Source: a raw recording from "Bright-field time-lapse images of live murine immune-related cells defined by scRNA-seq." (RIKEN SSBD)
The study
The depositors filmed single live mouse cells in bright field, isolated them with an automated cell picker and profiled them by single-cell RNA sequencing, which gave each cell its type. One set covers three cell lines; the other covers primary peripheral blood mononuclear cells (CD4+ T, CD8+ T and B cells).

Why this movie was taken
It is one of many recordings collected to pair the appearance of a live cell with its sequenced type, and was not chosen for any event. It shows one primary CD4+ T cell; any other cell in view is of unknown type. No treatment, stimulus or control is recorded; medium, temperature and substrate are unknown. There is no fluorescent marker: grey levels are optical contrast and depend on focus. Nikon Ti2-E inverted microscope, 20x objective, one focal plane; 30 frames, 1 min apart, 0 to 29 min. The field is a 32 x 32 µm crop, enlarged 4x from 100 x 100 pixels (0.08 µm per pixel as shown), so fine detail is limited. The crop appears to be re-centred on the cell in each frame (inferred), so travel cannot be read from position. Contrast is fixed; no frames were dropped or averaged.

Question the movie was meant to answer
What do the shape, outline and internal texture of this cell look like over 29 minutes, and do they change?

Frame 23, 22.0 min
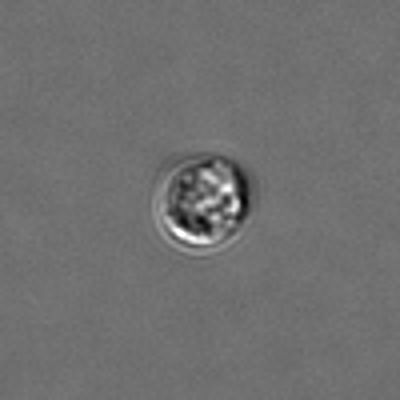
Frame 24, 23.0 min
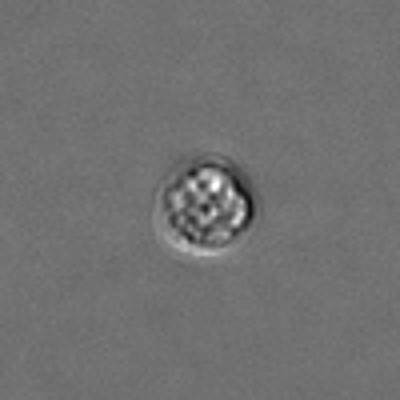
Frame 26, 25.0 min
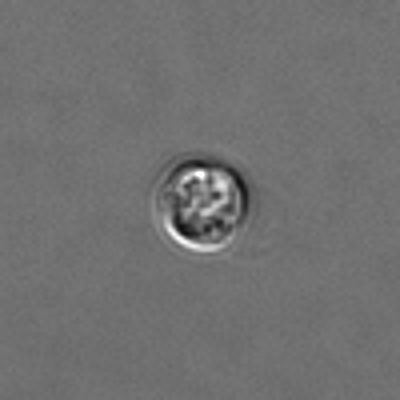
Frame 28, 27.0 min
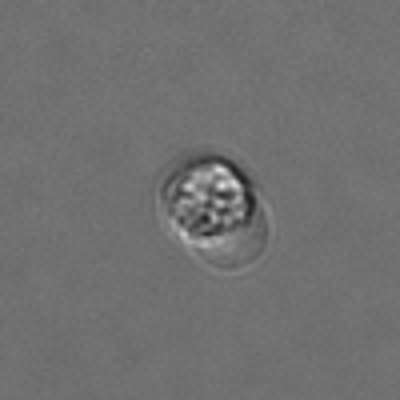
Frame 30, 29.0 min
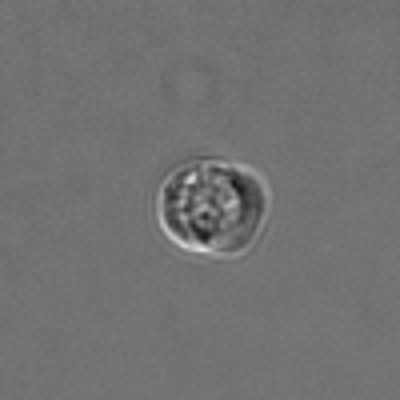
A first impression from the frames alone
The dome may be one nearly index-matched disc of constant size sliding against the cell, not a bleb that grows and retracts. Seen: when its edge first appears at 24 min the arc is already about as wide as it ever becomes. By eye, the arcs at 24, 26, 27, 28 and 29 min fit roughly the same circle, radius about 3.4 to 3.5 µm. What mainly changes is how far that circle's centre lies from the cell centre: largest at 26 min, smaller at 27 and 28, smallest at 29. The dark edge of the body looks complete across the dome's base at 26 and 27 min. Inference: a bleb normally changes radius as it inflates and retracts, whereas a separate thin round object that meets the cell and then slips under or over it would keep its radius. It would also start faint, wander around the edge, overlap the body as granular texture at 28 min and leave a crescent at 29 min. A red-cell ghost left from blood preparation, or a dead-cell ghost or large vesicle, would be about this size and this transparent. The notes consider only a bleb or a lamella. A real bleb on a turning cell remains possible and is perhaps still the simpler reading. The distinction matters because an attached foreign body would be imaged, and perhaps picked, with the sequenced cell.

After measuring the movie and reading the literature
Clear round lobe beside a blood T cell
In the last six minutes a pale, nearly circular lobe about as wide as the cell appears beside one T cell and closes in against it with little change in size; these pictures cannot tell whether it is a thin protrusion of the cell or a separate pale body stuck to it.

First, what is missing: membrane continuity, the uncropped field and the cell's reads, the tests that would separate protrusion from foreign body, cannot be run here.

For 24 minutes this blood CD4+ T cell is a round, mottled body about 7 um across. At 24 min a faint arc appears on its right, and until 29 min a clear round-edged lobe sits there. It is one event in one cell.

The first reader proposed a single disc of fixed size sliding against the cell. The geometry holds in 4 of 6 frames: radius 3.50, 3.74, 3.50 and 3.71 um at 24, 26, 27 and 28 min, a 7% spread against 5% for a round control cell. At 25 min the rim is too weak to measure and at 29 min the outline is squarish. The centre comes in from 3.7 to 1.4 um from the body's centre; a maximum at 26 min is not shown.

What the lobe is stays open. For a foreign body: it is full-width at first sight, the body is not reduced at 26 min, and free pale objects occur in the dataset. Against: the lobe contains grain above background, safest at 26 min, the hidden part of the disc is not seen, and no free disc is found earlier, though that search would miss rims weaker than 3-4 grey levels.

One of five other movies, a CD8+ T cell from plate2, shows a similar lobe from 23 min, with radius measurable in two frames, 3.28 and 3.38 um. At 26 min it has two arcs, one ending abruptly, and its core later enlarges. That suits a spreading cell, but a faint outer arc is still separate at 27 min, so a disc plus the cell's own rim also fits. Constant radius therefore does not settle the matter in either cell.

Could processing have made it? The crop and 4x enlargement limit detail but add no arc; the record states that no frames were averaged, and no duplicates were found. A displaced copy of the body matches in 4 of 14 frame pairs and fails in 10, so a double image is unlikely, not excluded.

A simple inflated bleb is disfavoured: a sphere this size needs 0.48-0.75 of the body's volume, and published T-cell blebs last under a minute. Clear organelle-free lobes on CD4+ T cells are known. The record mentions none of this and no source paper was found.

My reading: thin protrusion of the cell about 50%, separate body about 35%, blister 10%, artefact 5%. The finding is modest and mainly a caution.

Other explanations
A. Separate pale round body (red-cell ghost, dead-cell ghost, large vesicle) touching and sliding against the cell: about 35%. For: radius within 7% in 4 of 4 usable frames; full width from the start; body not reduced at frame 27; free pale discs drift in plate4_16 frames 1-8 and small rings lie near this cell at frames 29-30. Against: internal grain; squarish frame 30; hidden arc not shown (0 of 5 frames clear, 1 suggestive); a look-alike in a second cell would need a second coincidence or much debris; no free disc in the crop in frames 1-24. The last is weak: a synthetic ring is found at 3-4 grey levels, not at 2; frame 25's rim is 3.7.
B. Fluid-filled blister of a damaged cell: about 10%. For: large, clear, sudden; the textured area falls at frames 28-30 at a high threshold. Against: it moves in instead of growing.
C. Optical or file artefact: about 5%. A displaced copy of the body was tested: the match beats all rotated controls in 4 of 14 frame pairs (r 0.40-0.47) and fails in 10, including all three at frame 25, so a copy is not supported but the test is not clean, since edges correlate. No duplicated frames in the two movies tested (smallest difference 2.95-3.64 grey levels). Background rises slowly from 110 to 114, which makes no arc.

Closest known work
Nearest: PMC13170354 (opened in passages): bright-field time-lapse of activated human CD4+ T cells with organelle-free lamellipodia, rounded-cell blebbing and lamellipodial blebbing under HIV or ARP2/3 inhibition. Same: clear organelle-free lobe on a CD4+ T cell. Differs: activated, human, infected or drug treated.
PMC7028084 (opened in passages): mouse cytotoxic T cells; normal cells make lamellipodia, Arp3 knock-down gives blebs about 3 um wide, 19 s out and 32 s back, about five per leading edge. Differs: here one lobe about 7 um wide for at least 5 min, untreated as far as recorded.
PMC4632591 (opened in passages): bleb model, expansion 10-30 s, retraction 1-2 min. Differs: a model, shorter time scale.
PMC11687203 (title and opening only): red-cell ghosts are translucent; no ghost on a T cell.
Left as new: only the size, duration and near-constant radius in one cell, with one look-alike.

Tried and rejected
Free-centre ring search near the body locked on the body halo at frames 25-26; replaced by arc tracing (14, 18) and whole-field search (20). First interior texture test touched the dark flank; replaced by a check. The second cell's radius fit fails at frame 27 (3.46-4.87 um), and at frame 25 the trace followed the body (2.58 um). Outline-notch test dropped: about 2 to 3 shown pixels expected at frame 28, below one original pixel. 'Body does not shrink' was narrowed to frame 27 after a check.

